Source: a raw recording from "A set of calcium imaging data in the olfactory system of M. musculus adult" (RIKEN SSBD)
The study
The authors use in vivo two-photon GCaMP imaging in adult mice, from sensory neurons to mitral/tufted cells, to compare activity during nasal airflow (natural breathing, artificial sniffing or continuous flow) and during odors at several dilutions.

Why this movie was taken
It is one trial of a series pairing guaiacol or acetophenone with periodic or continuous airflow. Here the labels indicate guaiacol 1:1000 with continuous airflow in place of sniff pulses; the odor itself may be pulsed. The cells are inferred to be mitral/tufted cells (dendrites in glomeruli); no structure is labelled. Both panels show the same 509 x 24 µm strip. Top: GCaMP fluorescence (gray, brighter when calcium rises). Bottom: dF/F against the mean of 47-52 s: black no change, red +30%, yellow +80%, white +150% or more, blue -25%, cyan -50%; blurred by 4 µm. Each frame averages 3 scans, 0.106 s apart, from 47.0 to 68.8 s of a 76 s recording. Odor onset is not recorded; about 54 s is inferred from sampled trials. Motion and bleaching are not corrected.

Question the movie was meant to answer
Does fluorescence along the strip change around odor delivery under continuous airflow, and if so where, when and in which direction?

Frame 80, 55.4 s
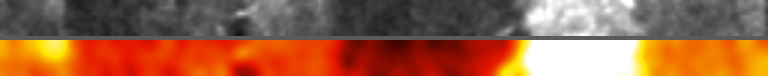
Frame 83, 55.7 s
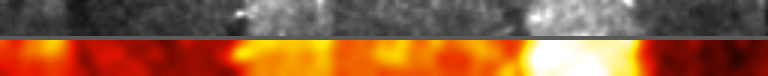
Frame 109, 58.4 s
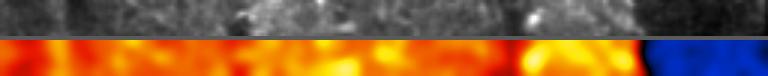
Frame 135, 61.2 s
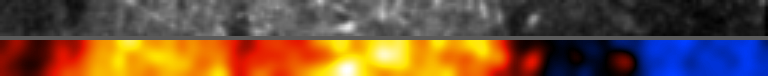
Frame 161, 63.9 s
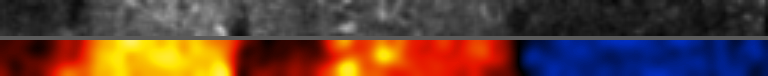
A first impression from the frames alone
Response dips early, builds over beats and peaks after the last odor-like pulse. This stretch peaks near +50% at 55.5 s, falls to about +17%, then grows over successive beats. Its maximum, about +84%, comes at 62.0 s, after the last strong-glomerulus peak at 60.6 s, and it is still near +40% at 68.8 s. Neighbouring units decay or fall below baseline in that period. A peak after the rhythm ends suggests slow or lingering receptor drive, recurrent excitation, or release from inhibition when the strongest glomerulus falls silent. The movie cannot separate these.

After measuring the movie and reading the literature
One smell map unit ramps up, outlasts odor
In a mouse's smell center, one patch of nerve endings answers guaiacol briefly, dips, then brightens over several seconds and stays bright after the odor-like pulses end, in all 3 guaiacol trials viewed and none of 3 acetophenone trials; the cause is untested.

The cause of this response cannot be tested with these movies: there is no odor, axon or glutamate measurement and no blank trial. What can be counted is its course.

Under guaiacol, a roughly 76-um stretch, probably one glomerulus, rises with the first pulse (0.48 at 55.5 s), dips to about 0.2, climbs beat by beat to 0.75-0.80, reaches 0.86 at 62.0 s, 1.3 s after the last pulse, and remains near 0.4 at the end. The early peak, dip, ramp and tail occur in 3 of 3 guaiacol trials; the ramp occurs in 0 of 3 acetophenone trials. The first reader's description of this movie holds, but the post-pulse maximum is weak. Comparing tops of beats, the gain after the pulses is +0.07 here (about 2.3 standard errors), +0.01 in 134 and +0.06 in 136; in 136 the late maximum only equals the early peak. Part of the step in the mean arises because troughs disappear when pulsing stops.

Saturation, bleaching and bleed do not explain the course. Fine texture does change late in the two continuous trials (r 0.71), so a small focal change or recruitment of other dendrites is possible there; the periodic trial keeps its texture (r 0.93) and still ramps. Slow indicator is excluded: the same pixels follow acetophenone pulses and fall below 0.1 within about 0.6 s. Odor and dilution change together, however, and acetophenone trial 129 has its own late rebound.

The first reader offered lingering receptor drive, recurrent excitation, or release when the strongest glomerulus stops. The last is weakened. That unit falls below baseline at 61.4, 60.7 and 57.9 s, while half the rise is reached at 57.9, 57.5 and 59.3 s; its earliest stop goes with the slowest rise, and the slope shows no clear increase when it stops. Airflow also differs in the third trial. Release linked to the right-edge unit fits the onset of the ramp in two trials and fails in one.

The best remaining account, about even odds, is slow receptor-driven input from lingering guaiacol, possibly with local circuits. The right-edge unit recovers (64.4-66.3 s) as the stretch decays, but a neighbouring patch returns to baseline meanwhile, which a general residue does not predict.

The source paper was not found and the record has no text. The nearest opened paper, PMC8059884, already reports facilitating and prolonged glomerular signals and adaptation of the most sensitive glomerulus while others facilitate; PMC13066794 reports long post-odor dendritic activity. What remains is a well-resolved case with a within-pixel odor control: a new case of a known kind.

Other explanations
1) Release from inhibition when G stops: order is wrong in 2 of 3, and no clear slope increase in 3 of 3. G declines gradually and 136 also differs in airflow, so graded release is not excluded. S is antiphase to G beat by beat (r -0.51, -0.73, -0.26), but S lags the pulses, so latency suffices. About 10%.
2) Release linked to E shutting off: E crosses baseline at 56.1, 55.6 and 55.5 s, near S's dip. S then climbs at 0.14 and 0.17 per s in 133 and 134 but is flat (-0.001) in 136 although E stays silent. 2 of 3 for, 1 against. About 6%.
3) Recurrent, mGluR-like or cortical activity sustaining the response without odor: compatible, not testable here. About 20%.
4) Trough filling when pulses stop: explains M's step in 133 and 134 and part of S's step in the mean; in 134 it explains the whole post-pulse step. It does not explain the ramp or the tail. Counts as a correction, not a cause.
5) Optical or processing artefact: small focal shift stays possible in 133 and 134 (late texture r 0.71), but 136 shows ramp and tail at r 0.93. Drift, bleaching, bleed and saturation do not account for the course. About 6%.
6) Spontaneous slow state change: no blank trial. 129 shows one multi-unit late event, but the ramp in 3 of 3 guaiacol trials argues against it. About 8%.

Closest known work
NEAREST, opened: PMC8059884 (Moran et al. 2021). Glutamate onto mouse MT dendrites shows slow facilitating rises and prolonged increases returning slowly after offset; at higher concentration the most sensitive glomerulus adapts while others facilitate; MT calcium follows glutamate. What is left as new: one glomerulus with early peak, dip, ramp and multi-second tail under controlled airflow, with the same pixels following every pulse of another odor. This is an increment, not a new phenomenon.
PMC13066794 (opened): MT-dendrite imaging, 5-s odors, OFF responses persisting long after offset, ON and OFF sets nearly exclusive; proposes release from inhibition. G under acetophenone (little response, then up after offset) resembles its OFF units. S differs: it ramps during pulses and continues.
PMC8578712 (opened): APV+NBQX reduced adaptation or enhanced tonic glutamate signals; direct OSN drive predominates.
PMC3610170 (opened by keyword): apparent offset responses can follow sniff bursts in awake mice; airflow here is labelled as controlled.
PMC4585128, PMC7335155, PMC8474650: abstracts only, not opened (habituation, antagonism, adaptation).

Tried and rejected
Saturation and repeated frames, bleaching and whole-patch motion: do not produce the course. Small focal change: not rejected for 133 and 134. Indicator decay: rejected by acetophenone in the same pixels. Mixture of sub-regions: 20-px bins agree from x 110 to 210. G-stop trigger: not supported. E-shutoff trigger: fails in 1 of 3. Inhibition from beat antiphase: ambiguous with latency. Post-pulse growth as a general rule: rejected, 134 has none. Projection, averaging and excerpt: each frame averages 3 scans (0.106 s), sampling a 0.6-s beat 5-6 times, so single peak heights can wobble but a multi-second ramp cannot arise; the 4-um blur cannot mix units across a 76-um stretch; a single plane leaves focal change possible; the excerpt stops at 68.8 of 76 s, so full recovery is unseen. Two last searches were refused at the limit, so the mGluR literature was not tested.

